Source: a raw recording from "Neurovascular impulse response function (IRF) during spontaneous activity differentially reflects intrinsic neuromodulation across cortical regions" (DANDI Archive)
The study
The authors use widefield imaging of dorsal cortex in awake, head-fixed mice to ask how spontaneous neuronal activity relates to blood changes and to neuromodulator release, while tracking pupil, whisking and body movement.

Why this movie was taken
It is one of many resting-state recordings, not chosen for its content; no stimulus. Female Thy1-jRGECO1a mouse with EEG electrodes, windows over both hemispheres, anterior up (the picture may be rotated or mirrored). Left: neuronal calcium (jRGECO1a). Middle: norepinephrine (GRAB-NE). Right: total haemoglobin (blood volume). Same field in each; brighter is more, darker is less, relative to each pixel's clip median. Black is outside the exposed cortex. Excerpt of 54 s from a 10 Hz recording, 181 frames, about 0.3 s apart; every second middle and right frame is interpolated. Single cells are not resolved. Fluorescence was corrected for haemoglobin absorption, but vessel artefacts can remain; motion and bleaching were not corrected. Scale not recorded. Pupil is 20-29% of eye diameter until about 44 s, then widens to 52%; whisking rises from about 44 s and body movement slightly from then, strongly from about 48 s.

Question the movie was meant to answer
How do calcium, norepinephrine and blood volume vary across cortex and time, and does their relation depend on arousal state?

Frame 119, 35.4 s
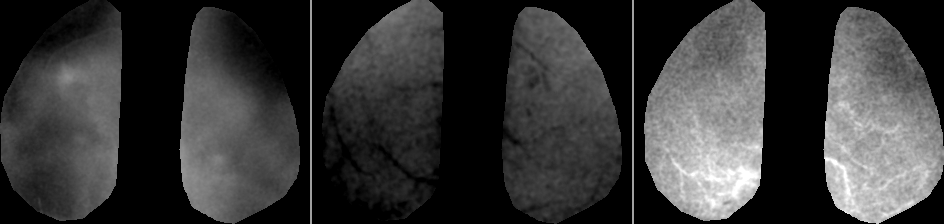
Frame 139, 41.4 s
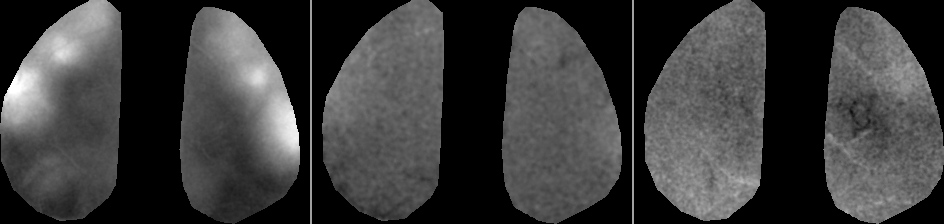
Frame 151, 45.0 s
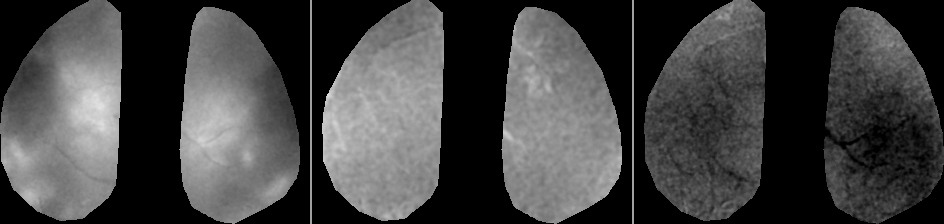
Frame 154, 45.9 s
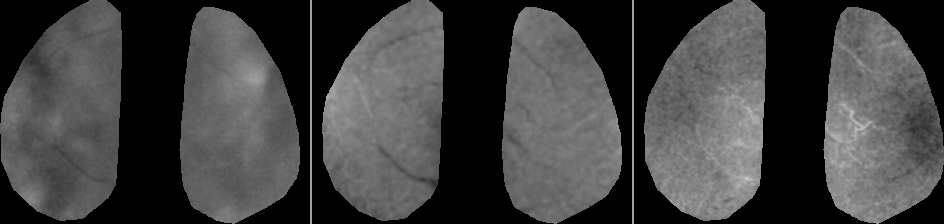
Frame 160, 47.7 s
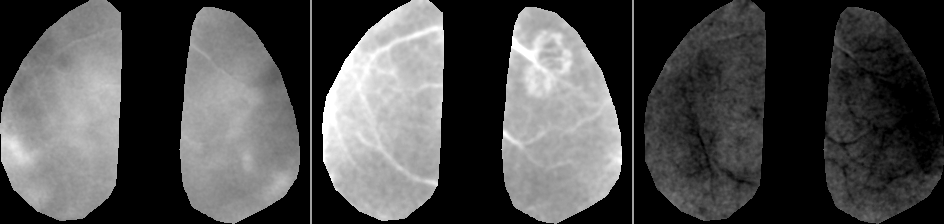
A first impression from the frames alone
GRAB-NE turns upward several seconds before pupil or whisking change, with blood flat. Seen (measured in the notes): GRAB-NE dips at 38.4 s without a matching blood rise, then rises 1.4% in both hemispheres between 40.2 and 40.8 s while mean blood is unchanged. It passes its median near 43 s, and the pupil widens only from about 44 s. Established: locus coeruleus activity can precede pupil dilation, and norepinephrine fluctuates on slow time scales in sleep. Inference: release restarts about 3 s before overt arousal, longer than the roughly second-scale pupil delay usually expected in awake animals. This might mean arousal from sleep, or a pupil held constricted. There is only one transition.

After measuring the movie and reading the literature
Norepinephrine signal starts rising shortly before pupil widens
In one mouse, on the one occasion seen, the cortical norepinephrine signal turned up roughly two seconds before the pupil clearly widened, but blood volume began falling at about the same time, a similar earlier rise had no pupil change, and leads of one to three seconds are already known.

The claim needs repeated transitions, fast pupil traces, EEG and a mutant-sensor transition. None is available: there is one transition, in one of six movies. What follows is about that event only.

The mouse has a small pupil and still whiskers until about 44 s, then becomes active. The first reader saw norepinephrine turn upward about 3 s before the pupil, with flat blood volume, and suggested release restarting early on waking.

The step exists. Between measured frames at 40.2 and 40.8 s the signal brightens 1.4% in both hemispheres and 99% of pixels, with mean haemoglobin unchanged. Blood is not flat beyond that: it falls from the next measured frame, and fits date its fall to 38.8-40.4 s, like the norepinephrine rise. The two changes are spatial mirrors. Regression at the quiet-period slope removes the later ramp. The mutant sensor's shallower slope leaves it, which speaks against absorption alone. True vasoconstriction by norepinephrine cannot be separated from contamination here.

The step is not unusual. Two quiet steps were as large, and a near-equal three-sample shift at 33.6 s came without pupil change. Steps this size occur in 5 of 5 other movies, including the mutant. Against the chance reading, the five-sample shift is larger than any quiet one at most regression slopes. A further warning is that the change image at 40.8 s has the strongest vessel-edge displacement of 71 quiet intervals, although the blood panel does not move. The raw excerpt keeps every sixth frame unaveraged, so aliasing is possible.

The pupil onset was placed late. Bins of 20, 21, 23, 30 and 38% fit a start at 42.3 s. The lead is then about 2 s, 95% range 0.6 to 3.8 s raw and -0.9 to 9.3 s after correction. A low-pass of corrected norepinephrine without added delay predicts the transition bins. Raw norepinephrine over 30-54 s prefers a 2 s lag, while the whole clip prefers none, so timing is not settled.

Leads of this size are in print: about 1 s for noradrenergic axons and 2.6 s for locus coeruleus spikes. GRAB-NE dimming with vasculature is documented. The abstract links norepinephrine, pupil and constriction but gives no lead; the full paper was not found.

Seen: the step, the blood fall, the later pupil rise. Untested: release as cause, and sleep, which is plausible because head-fixed mice often doze. I read this as ordinary norepinephrine-pupil timing with an uncertain onset (about 65%). An unusually long lead on waking remains possible, at about 5%.

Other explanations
Rivals overlap, so percentages do not add to 100.
1. Residual haemoglobin absorption makes most of the 40.8-43.2 s ramp (about 30%). For: concurrent Hb fall, mirrored map, zero-lag anticorrelation, ramp gone after regression at -0.95. Against: no mean Hb change at the step; with the mutant's slope of -0.18 the ramp and a 1.40% shift survive; true vasoconstriction by NE would give the same anticorrelation, and regression would then remove real signal.
2. Chance step before the real rise at 43.8-48 s (about 20%). For: near-equal three-sample shift at 33.6 s, two equal steps, p anywhere 0.13-0.44. Against: the five-sample shift exceeds all quiet ones at slopes 0 to -0.95 (at -1.5 it does not, 0.47 against 0.58); p fixed 0.004-0.01.
3. Small image shift or focus change at 40.8 s (about 15% for the step). For: largest edge proxy of 71 quiet intervals; NE registration 0.1-0.5 px. Against: the Hb panel does not move (0.05 px), the rise is diffuse in parenchyma, whisking and body movement are at baseline (metadata), NE correlation between frames is only 0.41-0.56, so registration is weak, and a shift would not hold the level up afterwards.
4. Waking from sleep with NE leading by over 3 s (about 5%). For: small pupil and large slow calcium waves before 44 s. Against: no EEG in the movie, lead estimate about 2 s.

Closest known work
Nearest: PMC7963470 (passages opened): pupil follows LC spikes by 2.61 +/- 0.39 s (cross-correlation) and 1.89 +/- 0.25 s (spike-triggered). Same size of lead. Different: LC spikes, task, peak lag and not onset.
PMC5105162 (passages opened): NE axon activity precedes pupil by 0.98 +/- 0.04 s; LC stimulation dilates the pupil after 1.1 s. Same: NE leads pupil in still mice. Different: axonal calcium, many events.
PMC10089924 (passages opened): cortical GRAB-NE and pupil have a broad cross-correlation, and raw GRAB-NE dims with vasculature. Same sensor family and contamination. Different: two-photon.
PMC10238096 (passages opened): NA axons across dorsal cortex rise nearly simultaneously with whisking onset, before walking. Different: no multi-second lead over whisking.
PMC13524380 (passages opened): the rising phase of infraslow NE in NREM is coupled to microarousals. Sleep-scored; no pupil lead in the passages read.
PMC7758068 (passages opened): head-fixed mice often sleep during imaging, with raised HbT.
PMC12422181 (search result only): early NE surge in sensory-evoked awakening.
Left as new: nothing established; only an untested single-event hint that the lead might exceed 3 s on waking.

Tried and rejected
Lead of 3 s or more as the best estimate: fitting the pupil bins gives about 2 s. Blood flat: rejected beyond one step. Interpolation as the source: both endpoints are measured frames, but keeping every 6th frame without averaging can alias faster signals, and this cannot be tested here. Median subtraction and clipping: a per-pixel constant cannot create a step, and at most 2.6% of NE pixels are at the black limit per frame in this interval. Vessel-only signal: parenchyma shows it. Mutant control at an equivalent transition: not available; its pupil varies 61-70%. Cross-correlation for the lead: optimum too flat with 2 s bins. Motion: not rejected.

